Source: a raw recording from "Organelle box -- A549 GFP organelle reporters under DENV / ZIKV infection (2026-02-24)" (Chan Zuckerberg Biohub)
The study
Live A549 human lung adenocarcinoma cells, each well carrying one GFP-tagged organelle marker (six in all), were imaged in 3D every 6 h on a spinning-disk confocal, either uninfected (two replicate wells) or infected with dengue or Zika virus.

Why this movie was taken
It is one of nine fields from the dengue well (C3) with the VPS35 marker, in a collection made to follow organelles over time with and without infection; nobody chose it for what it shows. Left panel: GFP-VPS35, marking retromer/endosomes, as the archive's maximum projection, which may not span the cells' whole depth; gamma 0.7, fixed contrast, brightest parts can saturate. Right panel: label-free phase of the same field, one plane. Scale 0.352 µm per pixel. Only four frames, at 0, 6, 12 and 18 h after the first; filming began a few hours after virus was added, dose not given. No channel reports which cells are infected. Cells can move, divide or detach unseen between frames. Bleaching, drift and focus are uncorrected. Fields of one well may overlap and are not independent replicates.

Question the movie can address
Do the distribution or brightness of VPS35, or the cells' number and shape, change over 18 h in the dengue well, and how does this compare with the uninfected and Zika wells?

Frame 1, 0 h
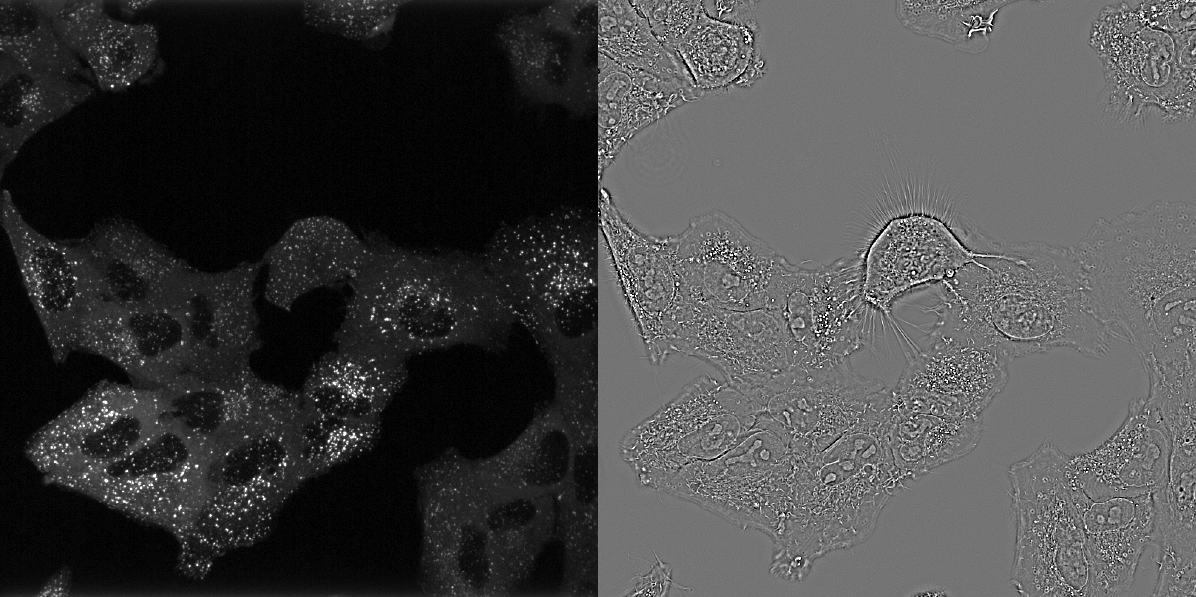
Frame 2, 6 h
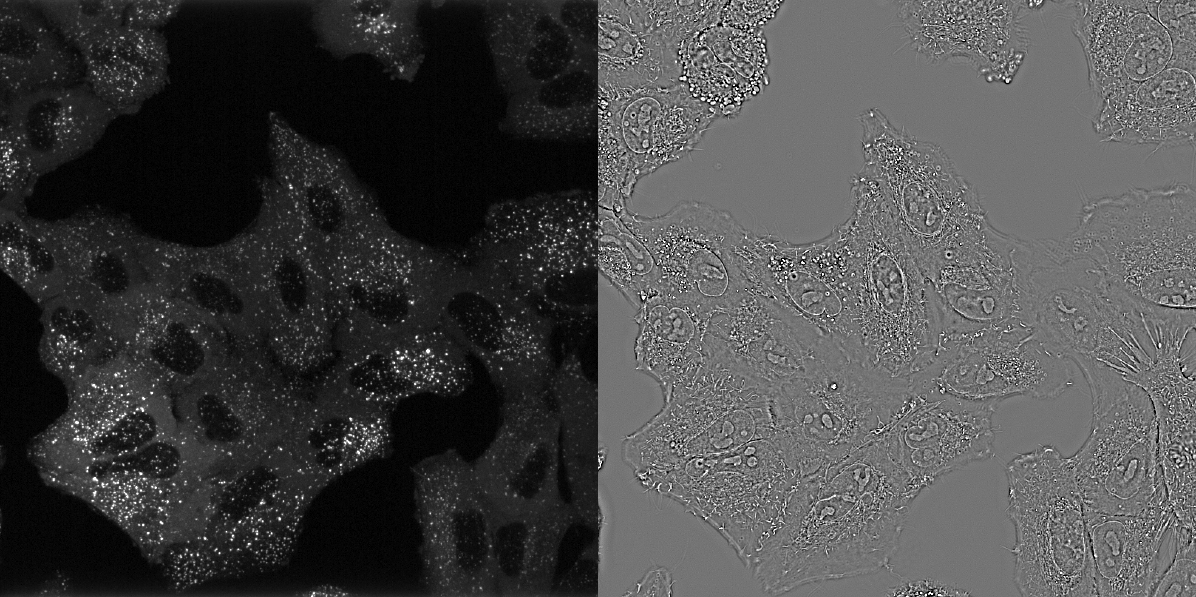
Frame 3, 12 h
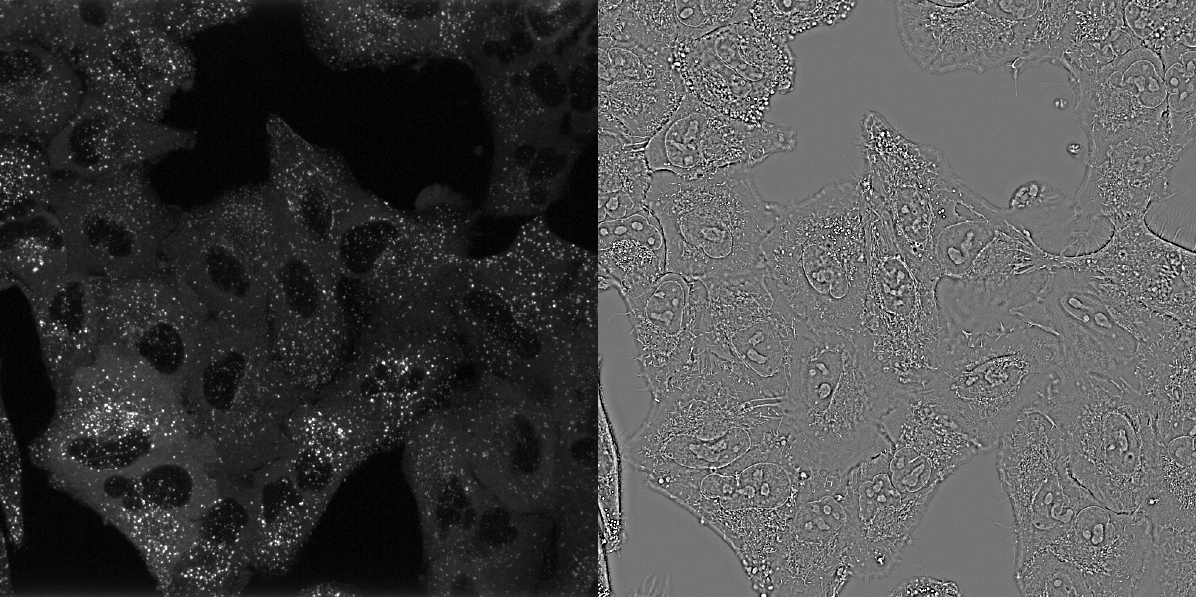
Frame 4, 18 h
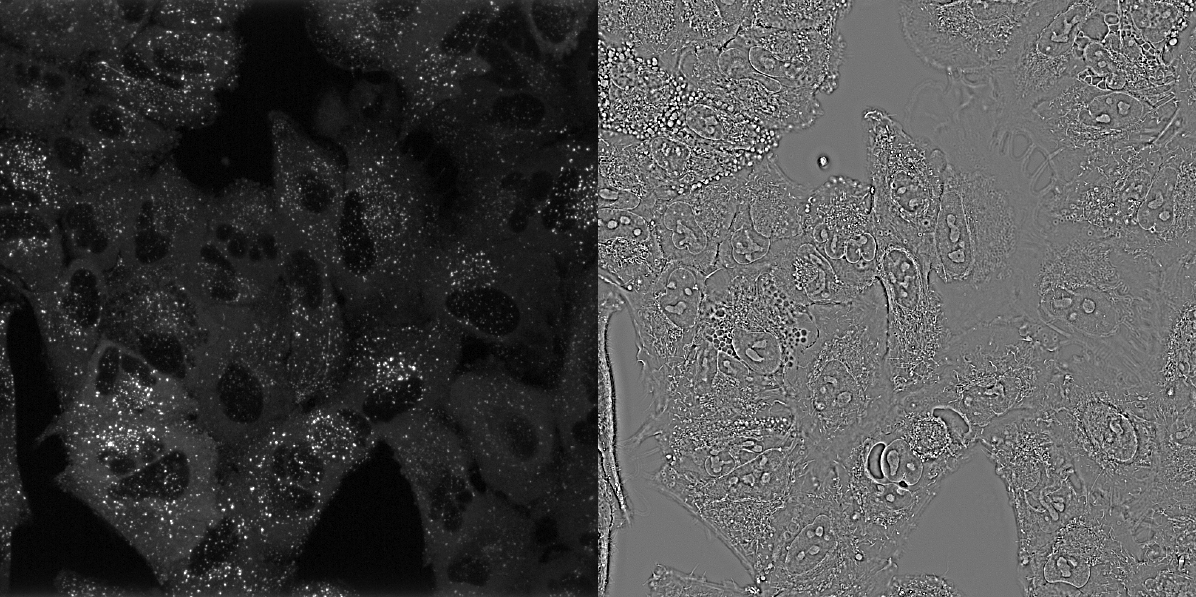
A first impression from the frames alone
Two crescent-shaped, VPS35-poor spaces appear around a long-lived bright-endosome cell, possibly cell-in-cell engulfment. Seen: at 18 h two curved clear spaces bracket a rounded mass rich in large VPS35 puncta; comparable crescents are not apparent at 12 h. The mass lies almost where a bright perinuclear endosome cluster sat at 12 h, so the crescents probably formed at or around one of the two cells with large bright puncta. The earlier notes did not make this link. Known: entosis and other cell-in-cell events leave a crescent-shaped vacuole and can push the host nucleus into a curved shape, and they occur in epithelial cancer lines. Inference: either the bright cell is being engulfed or it is engulfing a neighbour, and its loaded endosomes may go with the event. Large vacuoles inside one cell, or a fluid-filled cleft between overlapping cells, remain possible.

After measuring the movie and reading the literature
Crescent-shaped clear pockets flank one cell
In one dengue-well field, two crescent-shaped clear pockets appear between 12 and 18 h around one nucleus and its endosome cluster; this could be one cell inside another, but no boundary between two cells was found, so fluid-filled vacuoles in a single two-nucleus cell are nearly as likely.

One pair of clear crescents appears at one place, in 1 of 6 movies and 1 of 4 frames. Whether it is a cell inside a cell cannot be told: enclosure cannot be tested in one phase plane plus a flat projection, and the one test of two separate cells came out against it.

What is seen. At 12 h a nucleus with a bright VPS35 cluster lies beside a second nucleus, without large pockets. At 18 h there are two smooth crescents of 54 and 57 µm2 and a tiny third pocket between the nuclei. In the same outlines GFP fell from 36 to 27 and from 41 to 21, and phase contrast rose. The first reader's link to the 12 h cluster holds within about 3 px. But the crescents flank a nucleus plus its granular mass, not the mass alone, and a second nucleus lies flattened below.

What it is not. The pockets lack nucleoli, so they are unlikely to be nuclei. Three open clefts in other movies, one from an uninfected well, have medium-level GFP of 5-7; the crescents have 18-19, so cytoplasm or blur overlaps them in depth. GFP dimness alone is ordinary.

Readings, all inferred. Cell-in-cell is put at about 40%: the geometry fits entosis in adherent A431 and MCF7 cultures, where it occurs at 1.5-2% with a crescent host nucleus. Against it, GFP rises to 59 between the two nuclei at 12 h where a real border nearby dips from 42 to 19; cytoplasm has equal brightness inside and around the granular ball; and the right pocket was not shown closed. Vacuoles in one binucleate cell are put at about 33%, with cell-free giant vacuoles a published look-alike, and a cleft between overlapping cells at about 22%.

Could processing produce it? A maximum projection can stack two overlapping cells into an apparent inclusion, and a single phase plane can make an open cleft look closed. The crescents themselves appear in both channels, so display or focus alone is unlikely; their enclosure could be a projection effect. Six-hour gaps hide the formation.

No matching pair was seen in five other movies by eye, but detectors failed, so there is no rate and no infection effect. The record has no paper, and searches found no VPS35 or dengue link to entosis. If real, it is one more case of a known kind. The archive's 3D phase volume is the direct test.

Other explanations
1. Large fluid vacuoles in one, possibly binucleate, cell, shaped by nucleus and organelle mass: about 33%. For: no border between nuclei and uniform cytoplasmic GFP; small vacuole-like bodies in another cell of the field at 18 h. Against: those are small and round; two large crescents face one body.
2. Fluid-filled cleft between overlapping or adjoining cells: about 22%. For: the right crescent forms near a border seen at 12 h and is not shown closed; open clefts occur in DENV_7 and uninfected2_0. Against: those clefts have GFP 5-7, the crescents 18-19, so a cleft would need cytoplasm above or below it.
3. Nuclear lobes or micronuclei: about 3%. For: GFP equals nuclei. Against: smooth, no nucleoli, far stronger edges.
4. Focus, reconstruction or display artefact: about 2%. Phase and GFP agree in place and nearby cells look normal.

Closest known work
Nearest: PMC5624876 (passages opened): entosis in adherent A431 and MCF7 at a constant 1.5-2%; rounded inner cell, crescent host nucleus, early stage with round nucleus and nucleoli. Same: adherent epithelial cancer cells, flattened neighbouring nucleus. Differs: other lines, no virus, no VPS35, enclosure proved by electron microscopy. Left as new if real: only the A549, VPS35 and dengue-well setting, n = 1.
PMC5505699 (passages opened): entosis in adherent epithelium driven by mitosis. Differs: no A549 passage found; no mitosis caught here.
PMC10907354 (passages opened; abstract): review; crescent host nucleus, large entotic vacuole, cell-in-cell in lung cancer.
PMC11542918 (passages opened): giant vacuoles with no cell inside, distinguished from entotic ones; supports rival 1 as a look-alike. Differs: detached cells, actin disrupted.
PMC7822940 (abstract only): entotic vacuole pH; its abstract mentions no VPS35.

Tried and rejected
Phase-panel registration gave implausible shifts; GFP shifts were under 5 px. Dark-rim and smooth-pocket detectors were not specific. Circle fits to the rims failed for the right crescent, so concavity there is by eye. Testing GFP level as an inner/outer cell discriminator failed: levels are equal. Candidate crescents in DENV_7 and uninfected2_0 proved to be open clefts. A dengue link was rejected: 1 event, no infection channel.

